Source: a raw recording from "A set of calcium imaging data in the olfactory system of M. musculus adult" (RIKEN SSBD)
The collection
Two-photon GCaMP imaging in living adult mice, from sensory neurons and their axon terminals to mitral/tufted (M/T) cells of the olfactory bulb. It was made to compare activity during nasal airflow (natural breathing, artificial sniffing or continuous flow) and during odors at several dilutions. This is one recording of many, not chosen for what it shows.

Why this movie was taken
It is an octylamine 1:100 trial with continuous nasal airflow in place of sniff pulses; related trials use periodic airflow, one artificial sniff per 0.6 s. Odor, dilution and airflow are inferred from file labels, and M/T dendrites in glomeruli are also inferred. The GCaMP variant is not recorded. Both panels show the same 509 x 24 µm strip, 0.66 µm per pixel. Top: gray fluorescence, lightly smoothed. Bottom: dF/F against the mean of 47-52 s, with a 4 µm blur: black no change, red +30%, yellow +80%, white +150% or more, blue -25%, cyan -50%. 207 frames, 0.106 s apart, each the mean of 3 scans, cover 47.0-68.8 s of a 76 s recording. Odor onset is not recorded; about 54 s is inferred from sampled trials of the series. The odor may be pulsed. Detector offset, motion and bleaching are not corrected.

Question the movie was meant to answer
Does calcium signal along the strip change around octylamine delivery under continuous airflow, and if so where, when and in which direction?

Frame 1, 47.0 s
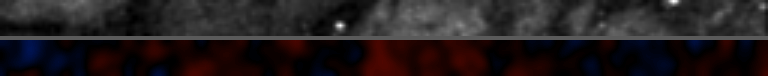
The mitral and tufted cells here are probably seen through their dendritic tufts in olfactory bulb glomeruli, where GCaMP fluorescence reports dendritic calcium. Each glomerulus collects axons from sensory neurons sharing one odorant receptor. Those axons release glutamate onto the tufts, while periglomerular and other local interneurons inhibit them, so an odor can raise calcium in some glomeruli and lower it in others. Sensory neurons also respond to airflow itself, and sniffing normally packages their input into bursts. Continuous flow removes that rhythm, so this trial asks what octylamine does to the bulb without it.

The strip crosses several patches of fine-textured neuropil separated by darker gaps, which may be vessels or glomerular borders. The clearest patch, mid-strip, spans roughly 80 µm, a plausible glomerular width, and the few compact bright spots could be small cell bodies or bright processes.

The tissue is in its pre-odor state, if onset is near 54 s. The mid-strip patch sits modestly above its own 47-52 s mean and the patch at one end slightly below. This may be ongoing, glomerulus-specific activity, but one frame cannot separate it from noise, slight motion or slow drift, and no strong response is present.

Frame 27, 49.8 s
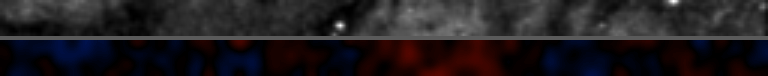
The tufts are still in their pre-odor state, and their calcium shows no sustained change, only small fluctuations in both directions. The mid-strip glomerulus-like patch falls from slightly above its mean at 47.0 s to near it within half a second, dips most clearly at about 49.3 s, and is modestly above again by 49.8 s. Its raised level in the first frame was therefore not a steady state, and the low signal at the end patch also came and went.

The 49.3 s dip extends beyond this patch into the dimmer neuropil beside it, while a patch farther along stays near or slightly above its mean. Shared spontaneous input or local inhibition could move neighbouring tufts together, since mitral and tufted cells are known to be active without odor. Slight tissue movement through the focal plane could do the same, and these frames cannot separate them. An octylamine response would need to outlast or exceed these swings.

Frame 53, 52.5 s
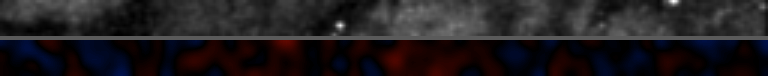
The tufts remain in their pre-odor state, with no lasting calcium change in any glomerulus-like patch. The mid-strip patch loses its 49.8 s rise within about 0.2 s and dips by about 5% at 51.2 s. The patch at one end has several brief rises of 4-8%, at about 50.2, 50.9, 51.7 and 52.2 s. At 52.0 s the dim neuropil between these two patches rises by about 10%, the largest swing here, but this has largely faded by 52.5 s.

The end patch and its dim neighbour are active at different moments, and neither drives a wave along the strip, so these frames do not show activity spreading between glomeruli. Their different timing argues against one strip-wide cause for all of them. Separate spontaneous input to each glomerulus could contribute, but so could noise, which weighs more in dim neuropil, or local tissue movement. The swings keep no 0.6 s beat, the interval of the artificial sniffs in related trials, so continuous airflow alone is not pacing these tufts in any obvious way, although fast modulation could be missed.

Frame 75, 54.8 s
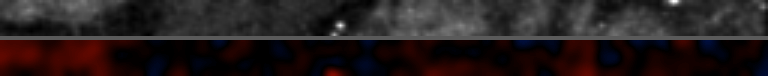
The tufts in the dim neuropil between the end patch and the mid-strip patch produce a brief calcium transient at 53.2 s. It averages only about 10% above the mean, similar to the 52.0 s rise, with small spots above 20%. It covers about 110 µm, stops near the darker gaps on either side and has faded by 53.7 s. The end patch rises by a similar amount one frame earlier, at 53.1 s, and falls as its neighbour peaks. The mid-strip patch barely changes and the bright spots stay in place, so sideways motion is an unlikely cause. The dim neuropil is therefore probably a glomerulus of its own, in which a small shared burst of sensory input or coupled mitral and tufted firing raised calcium together. Coming before the inferred onset and not lasting, it looks more spontaneous than odor-driven.

No sustained octylamine response has appeared by 54.8 s. The mid-strip patch dips by about 5% around 54.2 s and recovers, and the end patch, low at 53.7 s, is now raised by about 9%. That could be an early odor response or another fluctuation; only persistence would tell.

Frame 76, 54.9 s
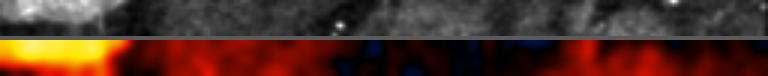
The tufts in the end glomerulus-like patch switch abruptly into strong activation: within about 0.1 s their calcium climbs from roughly 10% to 90% above the mean, well beyond any pre-odor swing. The raw GCaMP signal brightens across the same tissue, ending near the dark gap beside it. So steep a rise suggests that many dendrites were driven together, probably by a burst of sensory input that sister mitral and tufted cells share and may amplify through their electrical coupling.

The adjoining dim neuropil also rises, by about 15-20%, and tissue beyond the mid-strip patch toward the far end by about 5-15%, while the mid-strip patch stays near its mean. This selectivity and the steady bright spots argue against tissue movement, and fit glomeruli receiving input from different receptors. Size and timing make this the first good candidate for an octylamine response. The 54.8 s rise may be its leading edge, though it was no larger than the end patch's earlier fluctuations, and the response's persistence is still untested.

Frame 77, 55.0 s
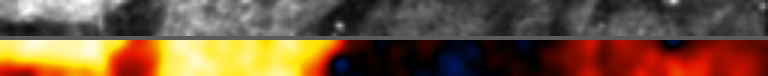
The tufts in the dim neuropil next to the end patch now switch on as well: within about 0.1 s their calcium climbs from roughly 17% to about 105% above the mean, while the end patch rises further, to about 120%. The newly active tissue covers nearly the same 110 µm or so as the 53.2 s transient and stops at the same borders, which strengthens the view that it is a separate glomerulus. It lights up as a whole, and the dark gap between the two rises much less, probably from blur or out-of-focus light. This looks less like calcium spreading through tissue than two glomeruli recruited about one frame apart, perhaps because their receptors differ in sensitivity or their inputs in latency. The end patch also led by one frame in the small pre-odor rises at 53.1-53.2 s.

The mid-strip tufts stay near their mean, so neither excitation nor inhibition is clear there. The tissue toward the far end now reaches about 20%, a weaker response that is still building in its outermost part. Selective recruitment strengthens the case for an octylamine response, but its duration remains untested.

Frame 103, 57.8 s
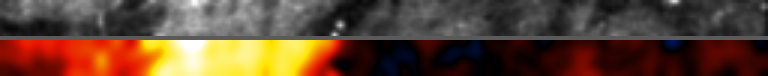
The two odor-activated glomeruli now respond in a train of pulses, together and about every 0.6 s. End-patch tufts peak at 55.0, 55.7, 56.3, 56.9 and 57.5 s, weakening from about 120% to 93% and falling to about 20-35% between peaks. Their neighbour follows each peak by about 0.1 s, reaching about 140% or more, near the display limit, and falling only to about 70-100%. Calcium clears and returns within each cycle, so neither response is a plateau. The neighbour's higher floor may reflect stronger drive or slower clearance.

No such rhythm was present before the response. Octylamine is therefore probably delivered in pulses at the interval of the artificial sniffs used in related trials, or its delivery disturbs the airflow at that interval. Either would synchronize sensory input to the two glomeruli. Intrinsic tufted-cell bursting alone explains so regular a shared beat less well.

The mid-strip tufts begin to oscillate in the opposite phase, with dips of about 5-7% at the neighbour's peaks and rises of up to 10% between them. Their average stays near the mean, so this is phasic modulation, perhaps lateral inhibition followed by rebound, rather than net suppression. The far-end rise weakens from about 27% to 10% over successive pulses, which suggests adaptation.

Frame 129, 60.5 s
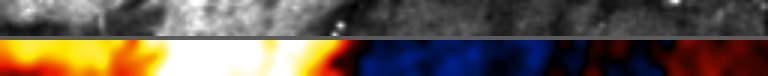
The two odor-activated glomeruli continue to fire in step, with five more pulses at about 0.6 s intervals. End-patch tufts peak at about 85-95% at 58.1, 58.7, 59.3, 59.9 and 60.5 s and fall to about 15-30% between peaks. The neighbour again lags by about 0.1 s, swinging between about 70-90% and 140-150%. The end-patch peaks have declined from about 120% at the start but are now nearly stable, so adaptation of this sensory drive is partial. Five seconds of regular, selective activation strongly supports a pulsed octylamine response.

The mid-strip tufts and adjoining neuropil, about 130 µm, keep moving the opposite way: they dip by about 3-10% with each peak and rise by about 4-9% above the mean between them. Local interneurons driven by the active glomeruli could inhibit these tufts each cycle, or their own sensory input could peak at another phase. The rises above the mean show that they are not simply held down. Sideways tissue movement at this rhythm is far too small to explain it, though movement through focus is harder to exclude.

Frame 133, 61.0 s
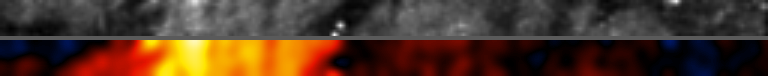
The two odor-activated glomeruli finish one more pulse, and the next fails to arrive. End-patch calcium falls from about 84% to its mean within 0.5 s, passing below the 15-30% floor of recent cycles when it should have begun to rise again. The neighbour stays near 150% until 60.7 s, then drops to about 70%, its usual trough. So it again lags by about one frame and keeps a residue. Such smooth declines suggest that pulsed sensory input has paused while calcium clears; GCaMP kinetics probably set part of the pace.

Mid-strip tufts go from about 8-10% below their mean to about 8% above it between 60.5 and 61.0 s, as the neighbour falls. This is the same opposite-phase rise that followed earlier pulses, so it does not by itself show a special release from inhibition or separate ongoing drive from residual calcium.

A missing pulse makes the end of pulsed odor delivery the likelier reading than another trough, although one missed beat cannot prove it.

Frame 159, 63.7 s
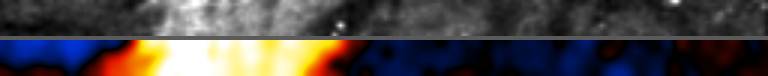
The odor-paced rhythm has stopped, and the two odor-activated glomeruli part ways. End-patch tufts go from excitation to suppression, reaching about 25% below their mean by 61.4 s, holding near 27% below until 62.5 s and easing to about 15% below by 63.7 s. The loss is concentrated in their brighter neuropil and reaches below resting level, so ongoing calcium activity has probably been reduced. The neighbouring glomerulus instead falls to about 60% at 61.2 s, then rebuilds smoothly to about 140% by 63.3 s. The end of pulsing at 61.0 s therefore did not end its activity.

Mid-strip tufts lose their last rise by 61.4 s and sink to about 5-11% below the mean at 62.3-63.3 s as the neighbour rebuilds. Tissue beyond them also dips by about 5-8% at 61.4-62.6 s, so suppression is not confined to the end patch. Lateral inhibition could contribute. However, in other mouse work suppressed mitral and tufted calcium usually came with reduced glutamate input (PMC8059884), so a pause or depression of sensory release is at least as good an explanation. The end patch recovers partly while the neighbour is still rising, which also fits poorly with inhibition from it alone.

Lingering octylamine or self-sustained firing could drive the neighbour's smooth return.

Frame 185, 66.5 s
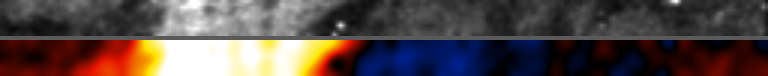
The end-patch tufts are escaping suppression while the neighbouring glomerulus remains strongly active. Their calcium climbs gradually from about 15% below the mean to near it by about 65.3 s, then drifts to about 7% above by 66.5 s, with no abrupt step. The neighbour stays at about 140% or more throughout, so its activity alone cannot be what held the end patch down. The slow return more likely reflects recovering sensory input or excitability, or fading local inhibition. The final rise is within pre-odor swings, so it is not clearly renewed odor excitation.

The mid-strip tufts now stay mostly 5-10% below their mean instead of oscillating around it. A lasting dip alongside lasting drive is compatible with lateral inhibition from the neighbour, but also with reduced sensory input or slow movement through focus. Uniform bleaching is unlikely, since the far-end tissue rises gradually by about 5%.

The neighbour's 0.6 s swings have not returned. The raw signal, which is not saturated across most of it, is also steady, so the plateau is real rather than a display ceiling. It suggests sustained input or self-sustained firing.

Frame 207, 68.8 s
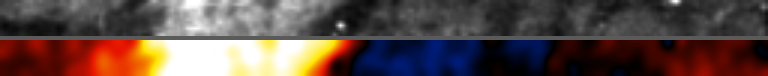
The strongest odor-activated glomerulus holds its plateau to the end of this window, about 8 s after the pulsed response stopped, with no sign of decay. Its tufts stay near or above 150% in about half of their tissue, and the raw GCaMP signal stays steady at about 80% of the height of its first odor pulses. Its own calcium fell substantially within 0.3 s between pulses, so maintained entry is the likelier cause, from lingering octylamine, other sustained sensory input or persistent M/T firing.

The end-patch tufts rise slowly, from about 4-7% to 12-17% above their mean from 67.7 s onward. Their suppression is over. The rise outlasts the brief pre-odor fluctuations, but returning excitability, weak input and slow drift cannot be separated. The far-end tissue also creeps to about 10%. The mid-strip tufts remain about 4-9% low, which lateral inhibition could explain without being shown.

Under presumed continuous airflow, then, neighbouring glomeruli show three outcomes: pulsed then sustained excitation, pulsed excitation followed by suppression and recovery, and opposite-phase modulation followed by weak suppression. Without a blank trial or known odor timing, octylamine remains the likely rather than proven cause.

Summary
In the olfactory bulb, mitral and tufted cells receive odor input through dendrites in glomeruli, and local interneurons can inhibit them. GCaMP here probably reports calcium in these dendrites. Before about 54.8 s, glomerulus-like patches fluctuated only weakly, by up to about 10%, with no 0.6 s rhythm. At 54.9 s the end patch switched on, and its dim neighbour followed about one frame later. Both then fired ten pulses at 0.6 s intervals until about 60.6 s. End-patch peaks fell from about 120% to 85%, while the neighbour swung between about 70-140% and the 150% display limit. Mid-strip tufts moved in the opposite phase, between about -10% and +10%, with little net change. When the next pulse failed to come at 61 s, the pair diverged. The end patch fell to about 27% below its mean, returned to it by about 65.3 s and ended about 15% above. The neighbour dropped to about 60%, rebuilt to about 140% by 63.3 s without rhythm and stayed there through 68.8 s, while mid-strip tufts settled about 7% low. Pulsed odor followed by sustained input or persistent firing could explain this.

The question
The movie answers this well for when, where and which way, but not for cause. Calcium rises strongly in two neighbouring glomerulus-like regions at 54.9-55.0 s and more weakly, with adaptation, toward the far end. It follows a 0.6 s beat until about 61 s. It then falls below baseline in the end patch and persists at high level in the neighbour. Compare 54.8, 55.0, 55.4, 61.0, 61.7 and 68.8 s. The mid-strip changes are small. Sideways motion does not explain their rhythm, but slow movement through focus could add to the late decrease. Two periodic-airflow trials of the same field show the same two excited glomeruli, a similar 6 s response and a similar later divergence. Their tufts also follow the airflow every 0.6 s before odor, by about ±15% mid-strip, whereas here that pre-odor rhythm is absent. Octylamine is the likely cause, but odor timing is unrecorded and there is no blank trial. The 0.6 s beat probably comes from pulsed odor, though odor delivery could also disturb the airflow.

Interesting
1. The end patch led its neighbour by about one frame both at odor onset and in small, roughly 10% rises at 53.1-53.2 s. The lag also recurred through the pulses. It may reflect receptor sensitivity, input latency or circuit delay. Confidence is high for the odor lag and low for the pre-odor parallel. Faster imaging of sensory axon terminals and tufts together, with blank trials, would help.

2. End-patch tufts were suppressed once the pulses stopped, yet recovered while the neighbour stayed active. The periodic trials show a similar drop of about 25-30%. I am confident of the sequence, not the mechanism. Reduced sensory release, local inhibition and post-excitation hyperpolarization all fit. In other mouse work, suppressed mitral and tufted calcium nearly always came with reduced glutamate input (PMC8059884). Glutamate-reporter imaging, with and without local GABA receptor blockers, would separate them.

3. The neighbour's activity rebuilt after the pulses into a smooth plateau here, but in the periodic trials the rebuilt signal swings with the 0.6 s airflow. This suggests that it is at least partly carried by ongoing sensory input, such as lingering octylamine or airflow-driven firing, rather than by self-sustained firing alone. Confidence is high for the plateau and moderate for the interpretation. Stopping the airflow after odor, with an odor sensor, would test it. Mid-strip tufts, in opposite phase here but roughly in phase with the odor glomeruli under periodic airflow, deserve the same test.

